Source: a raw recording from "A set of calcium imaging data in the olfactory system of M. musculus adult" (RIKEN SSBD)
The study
Two-photon GCaMP imaging in living mice of sensory neurons, their axon terminals in olfactory bulb glomeruli, and mitral/tufted (M/T) cells. The collection was made to compare activity during nasal airflow and during odors at several dilutions.

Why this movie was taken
It is one odor trial of many. The mouse is tracheotomized, with artificial sniffing at one cycle per 0.6 s (inferred). GCaMP3 reports calcium in olfactory bulb M/T cells (dendrites in glomeruli, inferred). Odor: butyric acid 1:100 (inferred from the file label) for 12 s; onset about 55 s is inferred from other trials, not recorded. Both panels show the same 473 x 24 µm strip, 0.66 µm per pixel, enlarged 3x. Top: fluorescence, fixed contrast. Bottom: dF/F against the mean of 48-53 s, blurred 4 µm: black no change, red +30%, yellow +80%, white +150% or more, blue -25%, cyan -50%. 257 frames, 0.109 s apart, each the mean of 3 scans, cover 48.0-75.8 s of an 81 s recording. No motion or bleaching correction, so shifts or drift can mimic changes.

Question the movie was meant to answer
Does the calcium signal in this strip change around the odor exposure, and if so where, when and in which direction?

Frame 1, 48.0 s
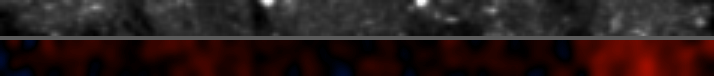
The strip most likely crosses several olfactory bulb glomeruli, where sensory axons carrying one receptor type release glutamate onto the apical tufts of mitral and tufted cells. Depolarization and spikes open calcium channels in those tufts, and GCaMP3 reports the calcium, lagging and smoothing the electrical activity. Periglomerular and other interneurons inhibit the same circuit, so an odor can raise calcium in one glomerulus and lower it in another. Because the airway is bypassed, artificial sniffs draw air through the nose at a fixed rhythm. Air alone can drive some sensory neurons, which are mechanosensitive; in earlier work artificial sniffing or steady airflow drove sensory axons in about half of glomeruli (PMC13116878). Butyric acid may therefore act on a circuit that is already active.

Now, about 7 s before the inferred odor onset, the cells are at rest but not silent. Patches of labelled neuropil, with brighter puncta that are probably dendrites, are separated by dim gaps, perhaps vessels or unlabelled cells around glomeruli. Most of the strip lies within a few percent of its baseline, but near one end a patch roughly 80 µm wide, about the size of a glomerulus, sits about 10–20% above its own 48–53 s mean. Its tufts are probably sharing sniff-driven or spontaneous input, although a focus shift could also contribute; one frame cannot separate these.

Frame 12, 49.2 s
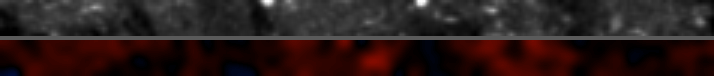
The tufts in the end patch finished a small calcium transient that was already fading when the recording began: their signal fell from about 12% above the mean to about 5% by 48.4 s and to baseline by 48.9 s. That is plausible for GCaMP3 after a short burst of spikes, as calcium is pumped out and the sensor releases it. The puncta there stayed in place as they dimmed, which argues against sideways movement and favours activity over the focus shift considered earlier, without excluding it.

The neighbouring patch, roughly 85 µm wide, behaved separately. Its signal dipped by about 4–5% near 48.3 and 49.0 s and rose to about 7% above the mean at 49.2 s. The patch at the opposite end of the strip dipped and rose with it, while the tissue between them, apart from one spot, moved less. The 0.6 s spacing of the dips matches the artificial sniff, so airflow is probably pacing some glomeruli more than others, though two cycles cannot show it. Sniff-linked brain movement could do the same. With the odor still about 6 s away, these fluctuations are the background a butyric acid response must exceed.

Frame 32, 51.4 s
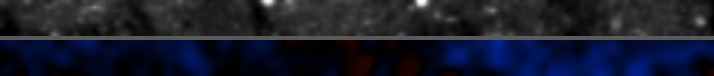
The mitral and tufted tufts are still in their pre-odor state, but two patches now show a clear rhythm. The patch beside the bright dendrite-like puncta and the patch at the opposite end dipped together near 49.5, 50.1, 50.7 and 51.4 s, with crests between, notably at 50.3–50.5 and 51.0 s. Swings of about 5–10% recurring every 0.6 s fit the artificial sniff. Air alone is probably exciting mechanosensitive sensory axons in these glomeruli, so their tufts receive a pulse of glutamate with each breath.

The roughly 95 µm central patch between them varied by only 1–2% after 49.5 s, so its glomerulus seems to be driven little by airflow. That contrast argues against sniff-linked movement, which should disturb neighbouring patches alike, and the tissue shifts sideways by less than 0.1 µm. The dip at 51.4 s is one trough of this rhythm, not odor inhibition, as it comes about 4 s before the inferred onset. It looks broader than the others because the end patch that began the movie raised had meanwhile drifted slowly to about 7% below its mean.

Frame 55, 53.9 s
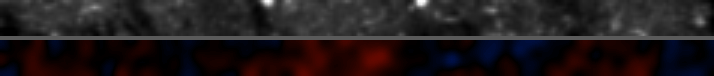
The mitral and tufted tufts are still in their pre-odor state, about 1.5 s before the inferred onset, and no patch has begun a sustained response. The two rhythmic patches continued their cycle, with dips near 51.9, 52.5, 53.1 and 53.8 s and crests near 52.2, 52.8 and 53.4 s. With more than nine cycles now seen, the 0.6 s period matches the sniff.

Airflow acting on mechanosensitive sensory axons explains best why the pulses are confined to particular patches. In them the puncta and the surrounding neuropil brighten together each cycle, as expected when calcium rises in the labelled dendrites; a focus change would more readily sharpen some structures while blurring others. Movement along the depth axis cannot be measured directly here, so a small contribution remains possible.

At 53.9 s the central patch is raised by about 5%, and its brightest spot by about 10%, with a slower rise that does not follow the sniff. Such patchiness suits separate glomerular inputs, and its size matches the earlier spontaneous changes.

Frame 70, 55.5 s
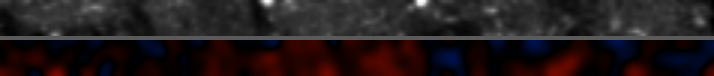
The mitral and tufted tufts have reached the inferred odor onset, but none shows a distinct butyric acid response. The two rhythmic patches dipped again at 54.3 and 55.0 s, each time to about 5–9% below their mean, and crested in between; the small dip near 55.4–55.5 s closes the next cycle. These troughs continue the series that was already running, so they are airflow-paced background and not odor inhibition.

GCaMP3 smooths fast events, but a 5–10% ripple at one cycle per 0.6 s is within reach of a sensor that decays over a few hundred milliseconds, so the tufts' calcium is probably rising and falling with each breath. The central patch was largely spared, as would follow if its receptor type responds weakly to air pressure.

At 55.5 s that patch is raised by about 5%, much as at 53.9 s. It could be an early response, but odor must still reach the receptors and recruit the tufts; only persistence across sniffs would distinguish it from flicker.

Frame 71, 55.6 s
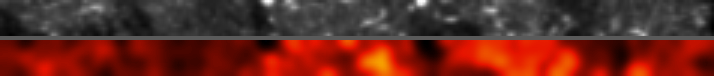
The mitral and tufted tufts have probably begun responding to butyric acid: within one 0.11 s frame GCaMP3 signal rose across most of the strip, well beyond the earlier flicker. The central patch and its neighbour, each roughly 90–100 µm wide, climbed most, to about 15–45% above baseline with a hotspot near 60%. The other patches rose by about 10–20%. Odor-bound receptors would drive sensory axons to release glutamate, and a synchronous burst of spikes would then let calcium into the tufts. Odor this concentrated often recruits many glomeruli, with unequal strength.

The dim gaps flanking the central patch stayed near baseline, so this is not a uniform brightness change. The rise starts about 0.1 s after the trough of the airflow rhythm, just where each earlier pulse began to climb, so the odor probably arrived with that inhalation. Several dendrite-like puncta brightened abruptly without moving; the same ones tend to light up at onset in other trials of this field, which suits calcium entering particular dendrites better than a chance focus shift. Persistence over the next sniffs will decide.

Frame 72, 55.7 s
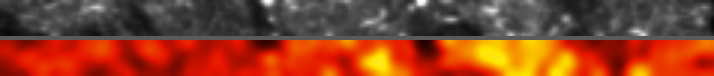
The tufts' calcium is still climbing, so the butyric acid response, as I read it, is building rather than flickering. The patch next to the central one now leads, with much of it about 55–80% above baseline, while the central patch sits mostly around 25–50% with its hotspot above 80%. Tissue toward the opposite end, among the least raised one frame ago, has reached roughly 20–40%. That weaker rise could reflect glomeruli whose receptors bind the odor less well, although scattered and out-of-focus light from active tufts could also add to it.

A rise lasting at least 0.2 s suits continued spiking plus GCaMP3's slow filling. The puncta look much as they did at 55.6 s and stay in place while the surrounding neuropil brightens, which favours calcium over a focus shift. The gaps flanking the central patch still lag. All of this falls within about one sniff cycle, so persistence remains untested.

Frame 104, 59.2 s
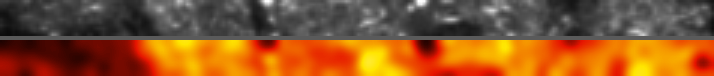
The mitral and tufted tufts sustained their butyric acid response across about six sniff cycles, which supports odor drive over flicker, and the response pulsed with every sniff. In the patch beside the central one, signal swung by about 20–25 percentage points each 0.6 s, in the phase of the pre-odor rhythm, so each inhalation probably renews glutamate release. The central patch now pulses too, although it barely did in plain air, so its rhythm is odor-driven.

The patch beside the central one peaked first, averaging about 110% above baseline at 56.4 s with spots well above 130%. The central hotspot followed at 57.0 s and the patch on its other side at about 57.5 s. By 59.2 s, a trough of the cycle, most active tissue had eased to about 40–80%.

I earlier treated the weakly responding tissue toward the opposite end as one region, but it contains two. The inner patch became strongly active, whereas the end patch reached only about 43% at 56.4 s and fell to about 10% by 59.2 s. A sharp border, following a dim gap, separates them, as expected of different glomeruli. Scattered light should have tracked the still-active neighbour, so it cannot be the main source of the end patch's signal.

Receptor adaptation and interneuron inhibition probably both limit the response; calcium alone cannot separate them. Puncta stay in place, arguing against movement.

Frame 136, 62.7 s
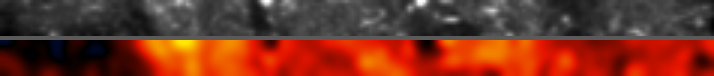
The mitral and tufted tufts keep responding to butyric acid with every sniff but with falling strength, although the odor should flow until about 67 s. Decline during presumed odor delivery suits receptor adaptation, interneuron inhibition or both, at rates that differ between glomeruli; in earlier work habituation to a 30 s odor was traced mainly to the sensory neurons (PMC4585128). The active patch bordering the weakly responding end patch held best, still about 50–70% above baseline across a cycle, whereas the central patch eased to about 25–50%.

Tufts at the other end fell most, to about 20–30%, but not smoothly: they dropped to about 35–45% by 60.7–61.0 s, rebounded to about 60% at 61.2–61.6 s, then fell again. This change is slower than the sniff pulses and largely absent nearer the centre, so it argues against simple bleaching. The same tufts showed a transient before odor, so spontaneous drive of this glomerulus probably adds to the odor response.

The weak end patch lost its sustained response and returned to a mean within a few percent of baseline. Each sniff still lifts it to about 5–8%, and its lowest points at 62.1 s lie only about 5% below baseline, so this is a faded response and not inhibition below rest.

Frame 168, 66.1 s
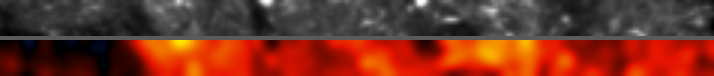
The mitral and tufted tufts have settled into a lower plateau that pulses with the sniff, about 1 s before the presumed odor offset, so the earlier decline has largely slowed. Glutamate renewed by each inhalation is probably being balanced by receptor adaptation and interneuron inhibition. The patch on the far side of the central one pulses most, between about 30 and 55% above baseline, and its cycle average hardly falls after 63.4 s. The active patch beside the weak end patch rose to about 59% at 63.9 s, fell to about 36% at 64.5 s, then recovered, a swing larger than one sniff normally gives. The central patch stayed near 20–40%, so drive still differs between probable glomeruli.

At 65.6 s the tissue moved: bright puncta dimmed or shifted by about 1 µm, oblique processes appeared, and the signal became speckled, before the picture returned within a few frames. The apparent rise toward the far end at that moment is therefore probably movement, not extra spiking. This is what movement looks like here, and the regular sniff pulses do not share it.

The weak end patch averages about 2% above baseline and still rises by about 5–7% with most sniffs. A few spots lie 5–10% below baseline in troughs, too few and too brief to call inhibition; its tufts still receive some paced input.

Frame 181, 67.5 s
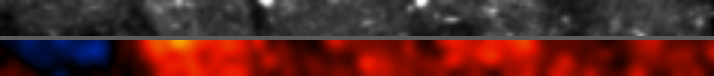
The mitral and tufted tufts still show their plateau as presumed odor delivery ends, and their signal swings strongly with the sniff. The patch on the far side of the central one alternated between roughly 45–55% and 25–30% above baseline, with lows at 66.4 and 66.9 s. Those lows keep the phase of the pre-odor dips, supporting pacing by the 0.6 s sniff. Each inhalation probably renews glutamate release, and between inhalations calcium is pumped out. The tissue does not shift in step with these swings, so movement adds little. The active patch bordering the weak end patch pulsed less.

The fall at 67.5 s does not yet show odor offset in those tufts; they were strongly active at 67.2 s, and the next trough was due.

The weak end patch gives the first sign of change. Its sniff pulse at about 67.2 s barely appeared, and by 67.5 s its tufts had slipped to about 5% below baseline, with spots near 10%, lower than any trough during the odor. Until then odor had kept this patch at or just above baseline, so the drop may mean that odor drive is ending. A neighbour-driven inhibition is less likely, since the neighbours had been active throughout.

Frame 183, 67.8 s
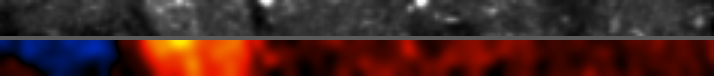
The mitral and tufted tufts have split into several behaviours that probably mark odor offset. In the central patch and the tissue beyond it, calcium fell from about 15–25% to 5–15% above baseline by 67.8 s. After the lows at 66.4 and 66.9 s, signal recovered within a few frames; this time, in the phase when it should recover, it kept falling. This suggests that odor-driven glutamate release was not renewed, leaving calcium to be cleared, with GCaMP3 lagging behind. Signal halved in about 0.3 s, no slower than the falls within each sniff, so those falls were within reach of calcium clearance and the sensor.

The active patch beside the weak end patch instead climbed to about 35–65%. Its receptors may be sensitive enough to respond to residual butyric acid, so its tufts still fire with the sniff; release from inhibition by quieter neighbours is a more speculative alternative.

The weak end patch dropped at the same moment as the others, from baseline at 67.3 s to about 8% below it. A step within half a second is too sudden for bleaching or slow focus drift. It probably uncovers a loss of the airflow-driven activity that patch had before odor, which remaining odor drive had masked.

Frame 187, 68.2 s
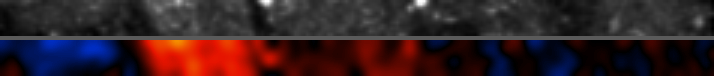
The mitral and tufted tufts are losing their butyric acid response at different rates, as expected if odor drive is ending. Beyond the central patch, calcium fell smoothly over about 0.4 s from about 10% above baseline to near it, with scattered spots slightly below. Those tufts are probably no longer receiving enough glutamate to replace the calcium being pumped out. The central patch kept roughly 5–10%.

The active patch beside the weak end patch stopped climbing and eased from about 35–65% to 25–45%, so its earlier rise looks more like a sniff-driven transient than growing activity. Residual odor may still drive its receptors.

A sniff-linked low was due near 68.1 s, so part of this fall may reverse; the next few frames will tell. Puncta stay in place. The spots below baseline beyond the central patch are still small and patchy. The weak end patch has levelled off at about 10% below baseline, and its sniff ripple has almost vanished, which suggests that air alone no longer excites its tufts as it did before the odor.

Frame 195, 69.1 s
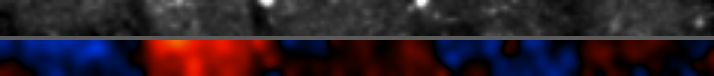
The mitral and tufted tufts did not regain their butyric acid response on the next sniffs, which strengthens the case for odor offset. Beyond the central patch, where a sniff-linked recovery was possible, signal instead sank further. The scattered low spots there joined into a region about 90 µm wide, averaging about 5–7% below baseline from 68.6 s onward. I dismissed those spots as too patchy, but they now form a post-odor undershoot. This region and the weak end patch are the two that pulsed most with plain air before odor, whereas the central patch, which hardly pulsed, slipped only to about 0–5% above baseline. The undershoot is therefore probably lost airflow-driven activity: sensory neurons adapted by odor, or lingering interneuron inhibition, could both cause it. Bleaching or drift would have no reason to choose the airflow-sensitive patches.

The patch beside the weak end patch remains the exception, at roughly 20–40%. It rose slightly at 68.3 s, dipped at 68.7 s, rose by 69.0 s and fell at 69.1 s. The spacing fits the sniff, so residual odor may still drive these tufts with each inhalation. The weak end patch stays about 10% below baseline.

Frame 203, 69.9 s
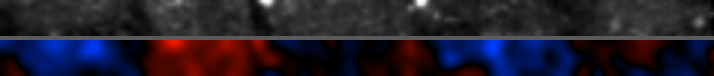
The mitral and tufted tufts beside the weak end patch are still pulsing with the sniff more than 2 s after the presumed offset, so their drive has faded but probably not stopped. Calcium there dipped to about 17% above baseline at 69.3 s, climbed back to about 27% at 69.6 s, then fell to about 13% by 69.9 s. Both lows fit the 0.6 s rhythm, so the last fall alone does not mark the end of the response. Residual butyric acid acting on sensitive receptors could renew glutamate release each cycle.

The central patch has now lost its response: its slight elevation disappeared by about 69.5 s and did not return when its neighbour rose at 69.6 s. Its tufts probably no longer receive effective odor drive.

The region just beyond it has sunk to about 9% below baseline, deeper in spots, and its breath-by-breath ripple is much weaker than before odor. This supports a lasting undershoot with loss of airflow pacing, probably from adapted sensory neurons. The weak end patch's deficit is essentially unchanged.

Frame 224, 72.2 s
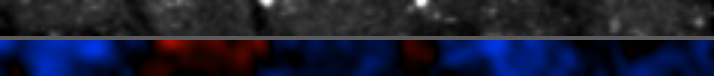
The mitral and tufted tufts beside the weak end patch still renewed their calcium about 3–4 s after the presumed offset, but the response is nearing its end. Their signal rebounded to about 23% above baseline at 70.4 s, eased to 13% by 71.0 s, reached 18% at 71.5 s, then fell to about 5% by 72.2 s. Residual butyric acid probably excites these glomerular inputs less with each sniff. The larger rises are about 1 s apart, and their lows fall near 69.9, 70.6, 71.0, 71.7 and 72.2 s, so pulses still roughly follow the sniff but vary in strength, as weak drive that does not fire every tuft on every breath would.

The 72.2 s fall is not purely local. The far patch lost its slight elevation, and the central patch, already slightly below baseline from 70.4 s, lies at about 4% below it. A low was due near 72.3 s, so part of the decline is one cycle's trough.

The undershoot beyond the central patch and the weak end patch's deficit persist at about 10–14%. Neither recovers as the neighbouring active tufts quieten, which weakens lateral inhibition from them. Both patches are the airflow-sensitive ones and fell around odor offset, so adapted sensory input remains a better explanation than drift or bleaching.

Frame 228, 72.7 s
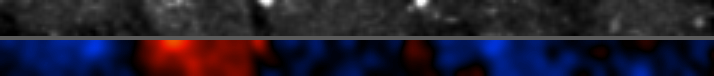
The mitral and tufted tufts beside the weak end patch have renewed their calcium again, about 5 s after the presumed offset, so I was too quick to call their response nearly over: the 72.2 s fall was largely a trough. Their signal climbed frame by frame from about 5% to 18% above baseline by 72.7 s, with a hotspot above 30%. The rise began around the low expected near 72.3 s, as if a new sniff had triggered glutamate release.

A steady 0.4 s climb confined mainly to one probable glomerulus, with puncta in place, suits calcium entry better than a shared focus shift. Residual butyric acid on sensitive receptors is plausible, but airflow or spontaneous bursts could also contribute, since another patch had a transient of roughly similar size before odor.

The central patch stays slightly below baseline. The undershoot beyond it and the weak end patch's deficit ease slightly at most, so they are not deepened by this neighbour's renewed activity, which further weakens lateral inhibition from it.

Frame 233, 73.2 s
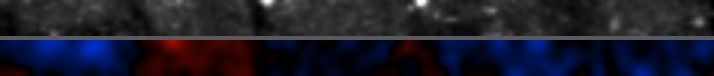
The mitral and tufted tufts beside the weak end patch are losing the calcium they gained in the last rise, and this time the next sniff has not visibly renewed it. Their signal slid from about 18% above baseline to roughly 7% by 73.2 s, with the hotspot fading too. That pace suits calcium being pumped out and GCaMP3 releasing it after spiking slows. The previous rise began around the expected low near 72.3 s, yet no rise followed the one due near 72.9 s. Drive is probably weakening, but one missed cycle cannot show it has stopped.

Beyond the central patch, the undershoot deepened to about 12% at 72.9–73.0 s and eased to about 6–7% by 73.1–73.2 s. The timing fits the sniff, so airflow probably still gives these tufts a small pulse, weaker than before the odor. A nearby punctum brightened in place as it eased, which calcium or a slight focus change could both produce. The weak end patch's deficit persists even as its active neighbour fades, again offering little support for lateral inhibition from it.

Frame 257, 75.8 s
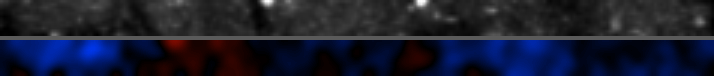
The mitral and tufted tufts beside the weak end patch fired at least one more weak burst before the recording ended, so the fade at 73.2 s was not the end of their activity. Their calcium stayed near 5–8% above baseline until 74.7 s, rose across nearly the whole patch to about 10–20% at 74.9 s, then fell to about 4% by 75.8 s. A rise filling one probable glomerulus suggests shared input to its tufts. More than 7 s after the presumed offset, spontaneous or airflow-driven input is at least as plausible as residual butyric acid.

The undershoot beyond the central patch deepened at 73.6–74.1 s, then eased to about 4% below baseline in brief pulses at 74.9 and 75.6 s, one sniff apart. The weak end patch also regains a small sniff ripple, though it still ends about 10% below baseline. Airflow pacing is therefore returning in part while the mean level stays low, as slow recovery of adapted sensory neurons would predict; lasting interneuron inhibition remains possible. Some bleaching cannot be excluded, but alone it would not remove the ripple and then restore it.

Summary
Odor-activated sensory axons excite mitral/tufted dendrites in glomeruli. Calcium enters the dendrites and GCaMP3 reports it with a lag, while interneurons and receptor adaptation limit the response. Before odor (48.0–55.5 s) two patches, the weak end patch and the one beyond the central patch, rose and fell by about 5–10% with each 0.6 s sniff, while the central patch hardly did; probably air alone drives those glomeruli. At 55.6 s, on the rising phase of a sniff, calcium rose across most of the strip within one frame. The patch beyond the central one peaked first, averaging about 110% above baseline at 56.4 s, and others followed by about 57.5 s. The response then pulsed with each sniff while declining to a plateau by about 64–66 s; the weak end patch returned to near baseline by about 62 s. From 67.4 s, near the presumed offset, most patches fell within half a second to a second. The two most air-sensitive patches went about 10% below baseline and lost most of their sniff pulsing. The active patch next to the weak end patch kept bursting, lastly at 74.9 s.

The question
Yes, calcium changes around the odor, in both directions. The increase is clear: broad but uneven from 55.6 s, strongest around 56.4–57.5 s, still present at 67.2 s, and gone in most patches by 69.5 s. It recurs with similar timing in three other trials of this field. Decreases follow the presumed offset: the weak end patch dropped below baseline from 67.4 s, and tissue beyond the central patch did so from about 68.2 s. Neither recovered fully by 75.8 s. The sudden start, the match to the air-sensitive patches and the repeat in other trials make drift or bleaching an unlikely main cause. Odor times are inferred, and without an air-only trial the movie cannot prove that butyric acid was the cause.

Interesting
1. The patches that pulsed most with plain air are those that later fell below baseline with weaker pulses. Along the strip the two maps match closely (correlation about -0.9, leaving out the still-active patch), in all four trials. Odor may adapt sensory neurons so that air excites them less; odor habituation has been traced to these neurons (PMC4585128). I am confident of the pattern, less of the cause. Image the axon terminals during air-only trials after odor, and block GABA receptors locally to test inhibition.

2. One patch outlasted its neighbours by several seconds (69.6, 72.7, 74.9 s). Its receptors may be sensitive enough to detect residual odor. The difference is certain and recurs in other trials; the cause is not known. Test several dilutions while measuring odor clearance, and image its sensory axon terminals.

3. The central patch hardly followed plain air but pulsed with every sniff during odor, so odor and airflow reach different sets of glomeruli on one shared rhythm. The pulses are unlike the brief tissue movement at 65.6 s, so I am fairly confident they are calcium; movement in depth could still add a little. Record sniff pressure, vary or stop the sniffing, and add a calcium-insensitive red marker.

